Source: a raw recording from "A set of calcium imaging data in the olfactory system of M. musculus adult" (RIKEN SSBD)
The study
In vivo two-photon GCaMP imaging (Olympus FV1000) of the adult mouse olfactory system, from sensory neurons to mitral/tufted cells. The collection was made to compare activity during nasal airflow (natural breathing, artificial sniffing or continuous flow) with activity during odors at several dilutions.

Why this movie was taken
It is one odor trial of many, not chosen for its content, and may be uneventful. It films olfactory bulb glomeruli; the labelled structures are inferred to be mitral/tufted cell dendrites. GCaMP variant not recorded. Odor: benzaldehyde 1:2000, inferred from the file label. Artificial sniffing, one cycle per 0.6 s (inferred). Stimulus times are not recorded; onset at about 43 s is inferred from other sampled trials in the series, and the end is unknown. Both panels show the same 497 x 24 µm strip, 0.66 µm per pixel. Top: gray fluorescence, lightly smoothed. Bottom: dF/F against the mean of 36-41 s, 4 µm blur: black no change, red +30%, yellow +80%, white +150% or more, blue -25%, cyan -50%. 265 frames, 0.106 s apart, each the mean of 3 scans, cover 36.0-63.9 s of a 70 s recording. Detector offset is not subtracted; there is no motion or bleaching correction, so tissue shifts can look like dF/F changes.

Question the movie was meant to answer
Does fluorescence along the strip change around the odor period, and if so where, when, in which direction, and with any relation to the sniff cycle?

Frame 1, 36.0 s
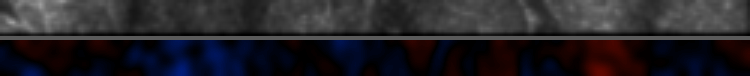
Olfactory bulb glomeruli are the first relay for smell. Sensory neurons expressing the same odorant receptor send their axons into one glomerulus, where they release glutamate onto the apical tufts of mitral and tufted cells, while local interneurons inhibit both partners. The labelled structures here are probably those tufts, and GCaMP brightens as spikes and synaptic input let calcium into them. The strip crosses about five or six brighter, finely textured patches, most roughly 60–80 µm wide as expected for mouse glomeruli, separated by dimmer gaps that probably hold periglomerular cells, unlabelled neurites or vessels.

Artificial sniffing draws air across the epithelium every 0.6 s. Airflow alone can drive some glomeruli, since sensory neurons in other work respond to mechanical pressure, so the trial asks what benzaldehyde adds: excitation, suppression or altered sniff locking, glomerulus by glomerulus.

The dendrites are now in their pre-odor state, about 7 s before the inferred onset. One glomerulus near one end of the row sits modestly above its baseline mean, while a dimmer zone toward the other end sits below it. These unequal levels may reflect ongoing or sniff-driven activity, but noise or slight tissue movement could produce them, and one frame cannot show rhythm.

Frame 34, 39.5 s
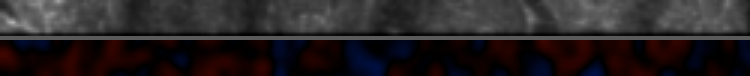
The dendrites already follow the artificial sniff before any odor arrives. In the tuft with the brightest fibres, at the end of the row opposite the one that was raised at 36.0 s, calcium signal rises and falls about every 0.6 s, with peaks near 37.1, 37.7, 38.3, 38.9 and 39.4 s. The swing averages about 10% across the tuft, and the largest peak, at 38.3 s, reaches about 12%, stronger in its core. The glomerulus raised at 36.0 s follows the same beat more weakly, by about 4–5%, as does the tuft beside the brightest fibres.

Each breath of clean air probably gives sensory neurons a small mechanical push, a drive to which both sensory axons and mitral and tufted cells lock in other work [PMC7378796]. The signal fills a tuft and weakens at the bordering gap while the texture stays in place, which favours calcium over tissue movement.

The tuft beside the second-to-last one, across the oblique gap, shows no beat above noise, so airflow drive differs between glomeruli. These rhythmic swings set the background that a benzaldehyde response must exceed.

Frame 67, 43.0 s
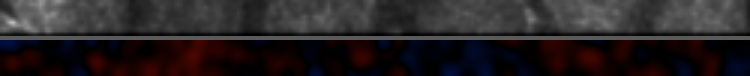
The glomeruli keep their weak airflow rhythm up to the inferred odor onset, and no benzaldehyde response is recognisable yet. The tuft with the brightest fibres still swings by about 10% every 0.6 s, so its lows near 41.6 and 42.2 s are the troughs of breaths rather than a spell of inhibition. The second-to-last tuft and the tuft beside the brightest fibres keep beating at about 4–5%.

Slower, separate fluctuations ride on this. The end tuft farthest from the brightest fibres averages about 10% above its mean at 40.6 s and is back at baseline by 41.0–41.3 s. Its neighbour reaches about 9% at 41.3–41.4 s and falls by 41.7 s. The dim gap between them changes little and the tuft texture holds its place, so a shift of the whole strip is an unlikely cause.

Each glomerulus gets its own receptor-specific input, and in other work its external tufted cells burst together and drive the shared tuft. Such bursts, or uneven airflow drive, could give these small staggered peaks.

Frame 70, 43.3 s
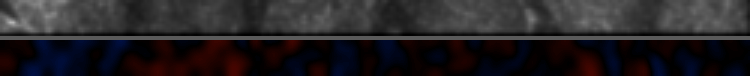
The glomeruli show no recognisable benzaldehyde response in the first 0.3 s after the inferred onset, only the next turn of the airflow rhythm. The tuft with the brightest fibres is about 6% above its mean at 43.1 s and slightly below by 43.3 s, as expected on the falling side of one breath. The far end tuft dips by about 4% at 43.2 s and is near baseline one frame later, a change no larger than its earlier noise. The other tufts stay within a few percent of their means.

This silence does not show that these glomeruli are insensitive to benzaldehyde. Half a sniff cycle has passed, and odor must still reach the epithelium, dissolve in mucus and trigger the cAMP cascade before sensory axons release glutamate onto the tufts. The onset time is itself inferred, so odor may not have arrived.

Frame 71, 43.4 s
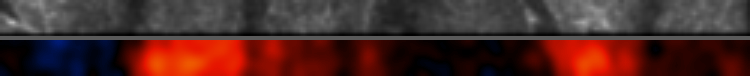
Two separate glomeruli respond together: calcium jumps within a single frame, about 0.1 s, in the tuft next to the one with the brightest fibres and in the second-to-last tuft at the opposite end. Each gains roughly 30–45%, well above the airflow swings of 4–12%, and the signal fills most of the glomerulus but drops sharply at the dim gaps. The fluorescence brightens with its texture in place, so tissue movement is an unlikely cause.

The likely trigger is the first inhalation carrying benzaldehyde. Sensory neurons with sensitive receptors would release glutamate, and the mitral and tufted cells sharing each tuft would fire together, helped by external tufted cells and dendritic coupling. An unusually strong airflow-driven burst remains possible until later sniffs are seen.

The other glomeruli differ: two are only weakly raised and another stays near baseline. The tuft with the brightest fibres remains slightly below its mean, but this is where the trough of its airflow rhythm is due, so odor-driven inhibition is not shown.

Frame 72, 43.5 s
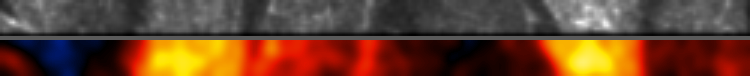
Calcium keeps building in the two responding glomeruli, which reach roughly 80–100% above baseline, about double their level one frame earlier. Two successive rises confined to the same tufts make noise or movement unlikely. Mitral and tufted cells are probably still firing through this inhalation, although GCaMP lags calcium, so part of the climb may reflect spikes already fired.

A third glomerulus, the middle one beside the first responder, now joins at roughly 30–50%, having been only weakly raised. It may receive weaker or later input from less sensitive receptors. Scattered or out-of-focus light from its neighbour could add to this, since the gap between them also brightens, but a raised strip at its far edge suggests dendrites of its own are active.

The next tuft stays near baseline and the end tuft is only slightly raised, so the drive is selective. The tuft with the brightest fibres is now low only in patches, with one edge raised, which weakens the case for uniform inhibition.

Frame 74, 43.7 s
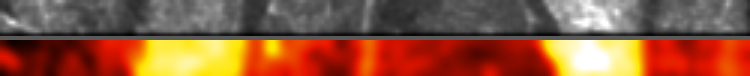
The response is now separating into two strong glomeruli and a weaker, broader recruitment. Calcium signal in the responder next to the brightest fibres climbs mainly by 43.6 s, then slows near 100%, while the second-to-last tuft keeps rising, its core reaching about 150%. Its mitral and tufted cells may receive stronger or longer sensory drive within this breath, though differing GCaMP levels or background light could also set these percentages apart.

The middle glomerulus stays near 35%, except for a small spot at about 70–80% by the gap facing its responding neighbour. A few strongly driven dendrites, or processes belonging to that neighbour, could give it. The previously quiet tuft reaches about 15–25% and the end tuft about 30%. The tuft with the brightest fibres turns positive, reaching about 16% as its next airflow peak falls due, slightly above its pre-odor peaks, so its earlier dip was a phase of the breath and not odor-driven inhibition.

These late rises may come from less sensitive receptors or from active dendrites out of focus. The slowing of the first responder about 0.3 s after the jump is probably the end of one breath's input, but a second breath is needed to show sniff locking of the odor response itself.

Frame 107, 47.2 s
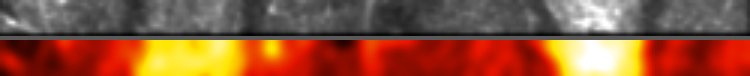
The benzaldehyde response beats with the sniff: the strong glomeruli stay active for more than 3 s, and each 0.6 s breath adds a fresh pulse. The responder near the brightest fibres peaks at about 130% near 44.1 and 44.8 s, then falls and rises with every cycle, by roughly 30%, while its peaks sink to about 90% by 47.2 s. The stronger glomerulus exceeds 150% across much of its tuft at 44.2–45.5 s and shrinks slowly toward a high core, and as it drops below the top of the displayed range its own beat becomes visible, about 0.15 s behind its partner. Glutamate is therefore probably released breath by breath. Receptor adaptation could weaken each pulse, as in other work with prolonged odor [PMC4585128], and inhibition of axon terminals could add.

The weaker tufts beat too. The one with the brightest fibres reaches about 35–37% at its peaks from 44.3 to 45.5 s, then falls toward 10–20%; airflow may contribute, because this tuft also responds in a companion trial with increased airflow. The end tuft peaks at about 50% near 44.4 s. The once-quiet tuft reaches about 35–40% at 44.0–44.5 s, then settles near 30%. The middle glomerulus's small spot falls from about 105% to 65–70%, in step with its strong neighbour, so it may hold that neighbour's processes or light.

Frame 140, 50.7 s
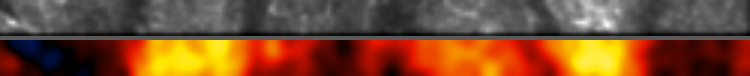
Both early responders go on pulsing with each breath while their drive slowly fades. The strongest glomerulus falls from about 130% to 75–100% and still swings by about 20% per sniff. The responder near the brightest fibres swings between about 50 and 80% around 48 s and between 45 and 70% by 50.7 s, so both decline and neither holds a plateau. Continued sniff-timed pulses show that benzaldehyde input is still arriving, so receptor adaptation or growing inhibition is likelier than odor ending.

The tuft beside the strongest one does the opposite, climbing from about 30% to 40–50%, mostly after 48.4 s. It beats with the sniff too, but about 0.2 s after the strongest glomerulus, which makes scattered light from that neighbour an unlikely source. Its brighter processes gain most while the texture of the end tufts stays in place, which argues against a shift of the whole plane. Slow recruitment of its mitral and tufted cells, or release from inhibition, could explain the climb.

The end tuft peaks near 33% at 47.9 s, then falls to about 10–15%. The tuft with the brightest fibres now swings between about 2 and 20% with each breath; its brief lows from 50.2 s are sniff troughs, so late inhibition is not needed.

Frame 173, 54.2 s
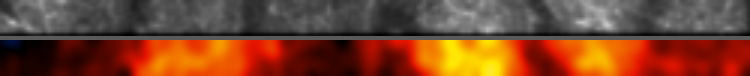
Activity is shifting to a different glomerulus: the tuft beside the strongest responder, weakly active at first, now carries the largest relative signal. Across the whole tuft it climbs from about 45% to peaks near 70% at 53.5 s, with its brighter processes near 100%, and its drops in between are sniff troughs rather than a lasting decline. Both early responders keep pulsing while they sink, the strongest from about 95 to 70% at its peaks and its partner from about 72 to 65%.

The three glomeruli take turns within each 0.6 s breath. The responder near the brightest fibres peaks first, the strongest about 0.15 s later, and the late tuft roughly 0.2 s after that, close to its first neighbour's trough. Different receptor kinetics, or inhibition that delays the late tuft's cells, could set this order. In other work tufted and mitral cells lock to different sniff phases [PMC7378796], so the tufts may also differ in which cells dominate.

Fading sensory input with continuing odor fits the shrinking pulses. The late tuft's mitral and tufted cells may be recruited slowly or freed from inhibition as the early responders weaken. The tuft with the brightest fibres beats between about 2 and 19%, and the end tuft varies between about 13 and 28%.

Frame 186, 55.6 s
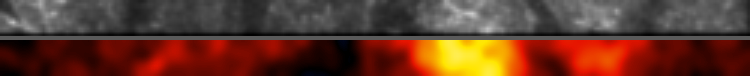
The two early responders lose their benzaldehyde drive together: their last sniff pulses come at about 55.0–55.1 s, and the pulse due near 55.6 s does not arrive. The responder near the brightest fibres falls from about 63% at 55.0 s to 18% at 55.6 s, and the once-strongest one from about 66 to 31%. The middle glomerulus, its small spot and the end tuft drop at the same time. A shared, abrupt loss of the pulses fits odor leaving the inhaled air, about 12 s after the response began, better than adaptation or inhibition growing separately in each glomerulus.

The late tuft instead stays at about 60–77% as a whole, with its brighter processes near 100%. Before the loss it kept peaking about 0.2 s after the once-strongest tuft and dipping as the other responder peaked, and it peaks once more near 55.3 s as both decline. Because it had been climbing for several seconds before the others dropped, it is not purely an off response; lasting excitation or release from inhibition are likelier.

The tuft with the brightest fibres still swings by about 10% with each breath and is rising again at 55.6 s, so the artificial sniff itself continues.

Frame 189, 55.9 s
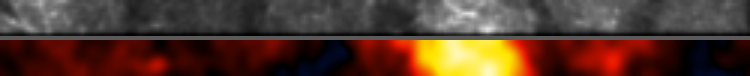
The late tuft's mitral and tufted cells take in still more calcium just as the odor-driven glomeruli fall silent. Its signal climbs over successive frames from about 76 to 89% across the tuft, with its brighter processes passing 120%, its highest level so far, and the fibres brighten in place. Its once-strongest neighbour decays from about 27 to 18%, with a small spot near 30%, and the other early responder from about 14 to 7%. Their smooth decay, with no new pulse, fits calcium and GCaMP relaxing after drive has stopped. The opposite change in the late tuft fits release from inhibition or an added off response on top of the excitation it already had.

The tuft with the brightest fibres peaks again at 55.7–55.8 s, at about 16%, on its usual beat, so breaths are still arriving while the early responders ignore them. The late tuft likewise passes a low near 55.6 s and climbs toward its next sniff-spaced peak, so part of this rise is its own rhythm. The middle and end glomeruli are back near their means, apart from small patches below that are too slight to call inhibition.

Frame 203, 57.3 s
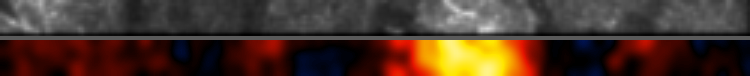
The two early responders have now essentially finished their benzaldehyde response, while the late tuft's mitral and tufted cells hold a plateau that still beats with the sniff. The responder near the brightest fibres reaches baseline by 56.6 s and the once-strongest one by about 57.2 s, apart from a small spot at its far edge. Their signals decay with time constants of about 0.4 and 0.5 s and show no clear 0.6 s pulse, so odor drive has gone. Small patches fall just below the mean, too little to establish an undershoot.

The late tuft stays at about 80–93% as a whole, about 115–130% in its brighter processes, with peaks near 56.0, 56.6 and 57.1 s and swings of about 9% per breath. The decay times of its neighbours rule out lingering GCaMP signal as the cause of a plateau this long, if the indicator is the same. Ongoing sniff-timed input therefore seems to act on cells that remain excited, through release from inhibition, an off response or self-sustaining firing.

The tuft with the brightest fibres beats as before and peaks at about 16–19% near 56.3 and 56.9 s, confirming that airflow continues.

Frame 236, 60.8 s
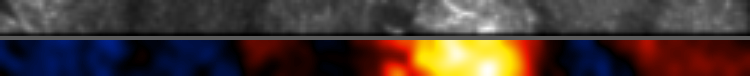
The late tuft's mitral and tufted cells keep their calcium raised for seconds after the early benzaldehyde responses ended, and even add to it. Its core climbs from about 100 to 113% by 60–61 s, with its brighter processes near 140%, and it still swings by about 7–9% with each breath. Continuing excitation, such as disinhibition, an off response or self-sustaining activity among coupled cells, fits this. A focal shift that brought its bright fibres into view is unlikely, because the fine texture of both end tufts and of the fibre at its border remains as it was before odor. In other work mouse bulb glomeruli carry post-odor activity for many seconds [PMC13066794].

The end tuft activates separately: it climbs from near baseline to about 25–30% at 58.9 s, then falls to about 10–15%. This transient spans several sniffs and may be a spontaneous burst or airflow-driven input.

The once-strongest glomerulus stays about 5% below its mean in its core from 58.5 s, with patches near 10%. The tuft with the brightest fibres still beats by about 10% per sniff, around a mean that slips from about 4% above to 2% above baseline, and its low at 60.8 s is a sniff trough. The first responder drifts slightly below its mean. Reduced ongoing drive, inhibition or bleaching could produce changes this small.

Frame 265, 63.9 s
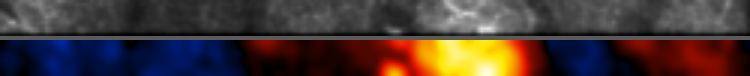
The late tuft's mitral and tufted cells are still loaded with calcium when the movie ends, about 20 s after the first benzaldehyde response. The signal eases from about 100% across the tuft near 61.4 s to about 80% at 63.9 s, with brighter processes at about 115%, and keeps beating with the sniff by about 7%. A small process in the dim gap beside it goes the other way, rising from about 32 to 38%, so it may belong to another cell or respond more slowly. Persistent excitation fits, by disinhibition, an off response or self-sustaining firing on top of airflow drive. The stable texture of the other tufts makes a lasting focal shift unlikely, although the tuft never returns to baseline for comparison.

The tuft with the brightest fibres swings between about 7% above and 7% below its mean every 0.6 s, so its highs and lows here are breaths. The first responder sits about 5–7% low and the once-strongest core about 5% low, which inhibition, reduced ongoing drive or bleaching could explain. The end tuft briefly averages about 19% near 61.5 s, then returns to about 10–15%.

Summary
In each olfactory bulb glomerulus, sensory axons carrying one receptor type excite mitral and tufted cells, while local interneurons restrain both. GCaMP in what are probably those cells' tufts reports the balance. From 36 to 43.3 s several glomeruli beat weakly with the 0.6 s artificial sniff, most strongly the tuft with the brightest fibres, by about 10%. At 43.4 s two non-adjacent glomeruli gained calcium signal together, probably as benzaldehyde first reached the sensory neurons. They reached about 130% and over 150% by 44.2 s, with weaker recruitment elsewhere. Each breath then renewed the response, with swings of about 27% and 20%, while both declined gradually, as adaptation or inhibition would allow. At about 55.2 s the pulses stopped in both and they fell with time constants of about 0.4–0.5 s, so odor probably ended then, some 12 s after onset. The glomerulus beside the strongest responder first rose only to 35–40%, climbed after 48.4 s, overtook the others by about 53.5 s and stayed at about 80–100% across its tuft to 63.9 s. Slow recruitment, disinhibition or self-sustaining activity could drive it.

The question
Answered for this trial, within its limits. Fluorescence clearly rises near the inferred odor onset: 43.3 s shows no response and 43.4 s shows two glomeruli jumping together. Direction and place are clear: mainly increases, confined to particular glomeruli and dropping at their borders. A sniff relation is also clear. The tuft with the brightest fibres beats at 0.6 s throughout, the early responders beat strongly only between odor onset and about 55.2 s, and the late tuft beats during and after the odor. During odor the responder near the brightest fibres peaks first in each cycle, the strongest one about 0.15 s later and the late tuft about 0.2 s after that. Inhalation times are unrecorded, so these are relative phases. Odor offset near 55.2 s is inferred from the shared loss of pulses; a companion trial of the same field with increased airflow also loses its response within about 2 s of this time. There the brightest-fibre, middle, strongest and end tufts respond within a few frames and the late one does not, so part of the drive here could be mechanical. Decreases of about 5–10% after 57 s could be reduced drive, inhibition or bleaching. One trial cannot exclude a chance coincidence with odor.

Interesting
1. The late glomerulus rises as its strongly driven neighbour declines, steps up when odor drive stops, and stays high. It began during the odor, so it is not purely an off response. Release from lateral inhibition is a guess, and strong lateral inhibition is sparse in other work [PMC6367436]; persistent post-odor activity is known there too [PMC13066794]. Stable texture in the other tufts makes focus drift unlikely. Varying odor duration and blocking GABA receptors locally would separate the mechanisms.

2. Three active glomeruli take turns within one sniff. The order is stable over many cycles, but its cause is not known: receptor kinetics, inhibition, or different mixes of mitral and tufted cells, which lock to different sniff phases in other work [PMC7378796]. Recording inhalation and imaging sensory axon terminals alongside the tufts would show whether the delay arises in the input or the local circuit.

3. The tuft with the brightest fibres follows the breath before, during and after odor, while the early responders follow it strongly only during odor. This suggests that airflow and odor drive are weighted differently in different glomeruli. Changing airflow and dilution independently over repeated trials would test it.

